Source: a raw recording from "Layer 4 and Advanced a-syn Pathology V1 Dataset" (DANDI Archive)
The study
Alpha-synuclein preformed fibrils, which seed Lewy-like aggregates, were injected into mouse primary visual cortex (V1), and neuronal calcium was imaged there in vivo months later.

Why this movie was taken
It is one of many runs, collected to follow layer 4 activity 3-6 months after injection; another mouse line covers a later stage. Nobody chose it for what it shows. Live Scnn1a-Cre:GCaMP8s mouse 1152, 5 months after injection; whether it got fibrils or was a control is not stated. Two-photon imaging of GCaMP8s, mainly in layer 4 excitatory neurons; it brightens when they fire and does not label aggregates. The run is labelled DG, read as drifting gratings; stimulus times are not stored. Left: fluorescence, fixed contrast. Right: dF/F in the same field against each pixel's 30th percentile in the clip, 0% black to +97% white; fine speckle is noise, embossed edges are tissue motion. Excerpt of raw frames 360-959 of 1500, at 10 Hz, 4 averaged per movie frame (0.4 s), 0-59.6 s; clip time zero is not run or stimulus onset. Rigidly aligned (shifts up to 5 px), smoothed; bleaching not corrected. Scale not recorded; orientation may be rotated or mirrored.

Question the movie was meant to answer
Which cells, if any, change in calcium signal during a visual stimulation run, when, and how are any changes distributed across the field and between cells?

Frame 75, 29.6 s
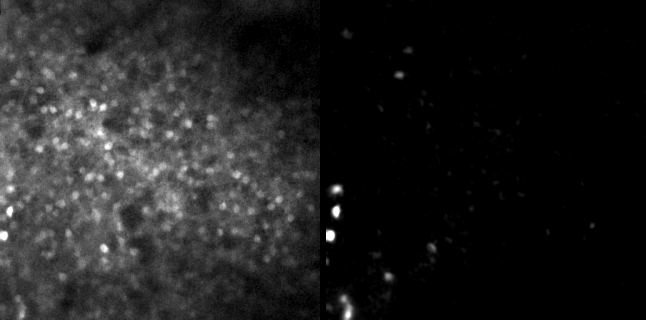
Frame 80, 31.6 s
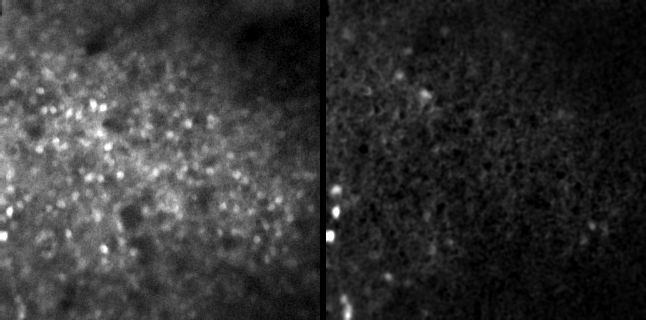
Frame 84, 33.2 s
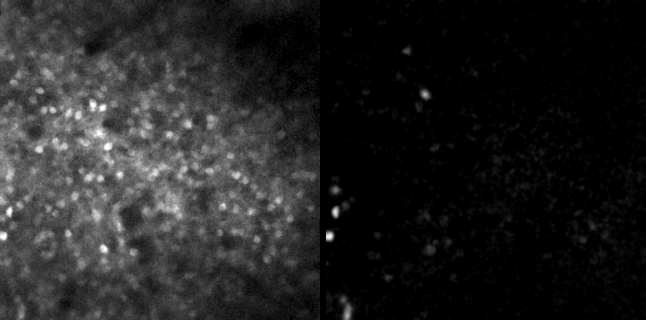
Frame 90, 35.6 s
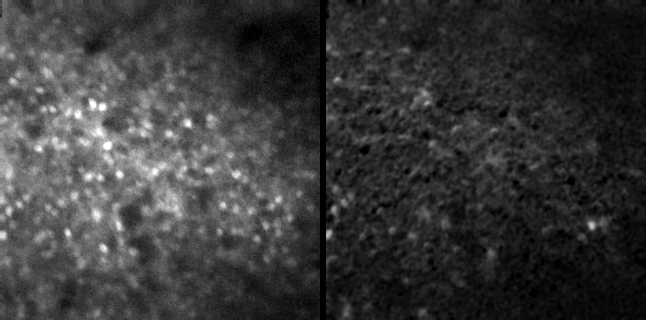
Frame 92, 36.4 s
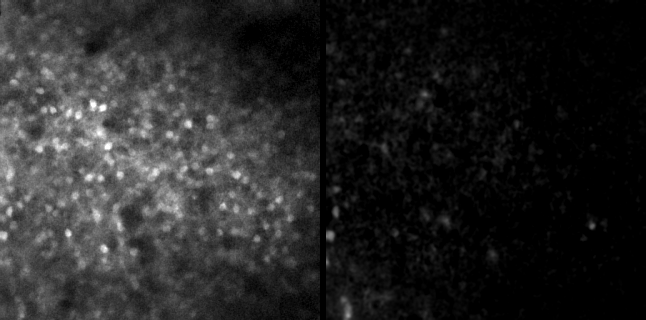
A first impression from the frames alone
The same local hand-over, edge trio then inner touching pair, may occur twice. Seen: two inner somata lead the last bout from about 51 s, after the middle trio cell fires at 48.0 s. Two faint patches in the same places next to the trio are already visible at about 32.0-35.6 s, one perhaps at 30.4 s, as the first trio bout is ending. The notes describe only the second hand-over. Inference: a repeated order within four or five adjacent layer 4 cells could reflect local recurrent connections, a stimulus moving through neighbouring receptive fields, or differing tuning. The first pass is weak and overlaps neuropil lifts and movement at 35.6 s, so repetition is suggested, not shown.

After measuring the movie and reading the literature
Two neighbour cells follow, but not one handover
In mouse visual cortex one cell weakly brightens about five seconds after its neighbours in both of their two bursts, but a second cell does so clearly only once, and in another clip of the same field these two cells fire without those neighbours, so a repeated local relay is not shown.

What cannot be tested comes first: stimulus times and running are not stored, and only 600 of 1500 frames of this run, and one other clip of this field, are available. The cause of any order is therefore open, and there are only two bouts.

Three cells at the left edge of this layer 4 field (U, M, B) burst at 24.8 s; U and M burst again at 48 s. Just inward lie two touching cells, I1 next to M and I2 beyond it. The reader suggested that the edge cells hand over to this pair twice. The full order occurs in 0 of 2 bouts.

The faint first pass is nevertheless real in I1. It is flat while M is at plateau, then climbs from 30 s to about 0.2-0.3 dF/F as M falls. The rise is soma-shaped and survives surround, sharpness and shift correction. I2 has only 0.1-0.16, partly present at trio onset. In pass two I2 leads (51.2 s) and I1 follows (52.8 s). What repeats is a delayed I1, 2 of 2; its lag depends on the criterion, 4.0-5.6 s, or 9 s at the strictest threshold in pass one.

The best control is the spontaneous clip of the same cells: I2 and I1 fire for about 20 s while the trio is nearly silent. So, in the one clip that tests it, the pair does not need the trio. The pair correlates 0.69 and 0.72, the only 1 of 227 neighbour pairs that high in both clips. This is weakened by optical bleed: removing 0.15 of I2 leaves about 0.5, and the spontaneous value no longer beats time shifts (p 0.053); who leads also reverses between clips. Four distant cells share both trio onsets (p 0.012 among active cells), but two of them only weakly, sharpness dips at both times, and 5% of other equally spaced times do as well.

Could processing have made it? Averaging to 0.4 s hides order within the trio but not lags of seconds. Display clipping hides peaks of M, B, U and I2. Rigid alignment leaves focus changes at both onsets. The excerpt limits the count to two. The 30th-percentile baseline is not used in the difference measures.

My reading: two nearby groups that overlap twice by whatever drives them; a local relay is disfavoured, not excluded. Recurring V1 ensembles and sequences are known, as are like-tuned neighbours. The record reports nothing on order, and no matching paper was found. Pathology cannot be invoked: injection is not stated.

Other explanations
1. Local recurrent hand-over from trio to pair (about 6%). For: I1 delayed in 2 of 2 bouts; circular-shift p below 0.002 for M to I1 in DG. Against: pair fires without trio; I2 not clearly delayed in pass one; B absent in pass two; lags of seconds. The shift test is too liberal: it also gives 0 in the spontaneous clip where M is nearly silent, and 9 other ROIs rank above I1; M to I2 gives p 0.39.
2. Differently tuned neighbours met in the same stimulus order twice (about 35%, a version of the best explanation). Untested: no stimulus times; spectra show no significant period in four DG clips or the spontaneous one (p 0.2-0.9). The pair also fires strongly in the spontaneous clip.
3. Arousal or running (about 30%, also a version). For: neuropil lift and sharpness dip at 24.8 and 48 s. Against: a similar lift at 38.4 s recruits 4 ROIs, only one shared, and not the trio.
4. Artefact makes the first pass: about 7% for I1, 35% for I2. I1 survives surround, sharpness and shift regression and is uncorrelated with sharpness (-0.11). I2's small lifts follow neuropil lifts.
5. Bleed I2 to I1 in pass two: explains the 50-52 s shoulder, not the 52.8 s step.

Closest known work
Nearest: PMC8376248 (passages read): ensembles of layer 2/3 V1 cells in spontaneous and grating runs, persisting over days; temporal sequences found with seqNMF (windows about 1 s) also persist. Same: recurring groups across spontaneous and evoked runs. Differs: layer 2/3, many repeats, statistics. Left as new: only a possible I1 delay of about 4-6 s in layer 4, on two events.
PMC4974656 (passages read): tuning similarity falls with distance (length constant 38 micrometres); not firing order.
PMC5030095 (passages read): running modulates layer 2/3 and layer 4 cells by context; a possible driver, no sequence.
PMC8643497 (passages read): PFF seeding in striatum, S1 imaging, higher whisking-related pairwise correlation; no order.
PMC5027246 (abstract only): correlated nearby layer 4 cells in barrel cortex.

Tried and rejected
Stimulus period: lag similarity in the main clip is high at nearly all lags; a 22.8-23.2 s hint vanished after normalising and leaving out the five cells; spectra not significant. Circular-shift lag tests for slow traces: too liberal. Earlier overlap p of 0.0016 counted U and M, whose onsets chose the times; replaced by 0.012 without them. M spill, drift, sharpness and neuropil as the whole cause of I1's first rise: rejected.

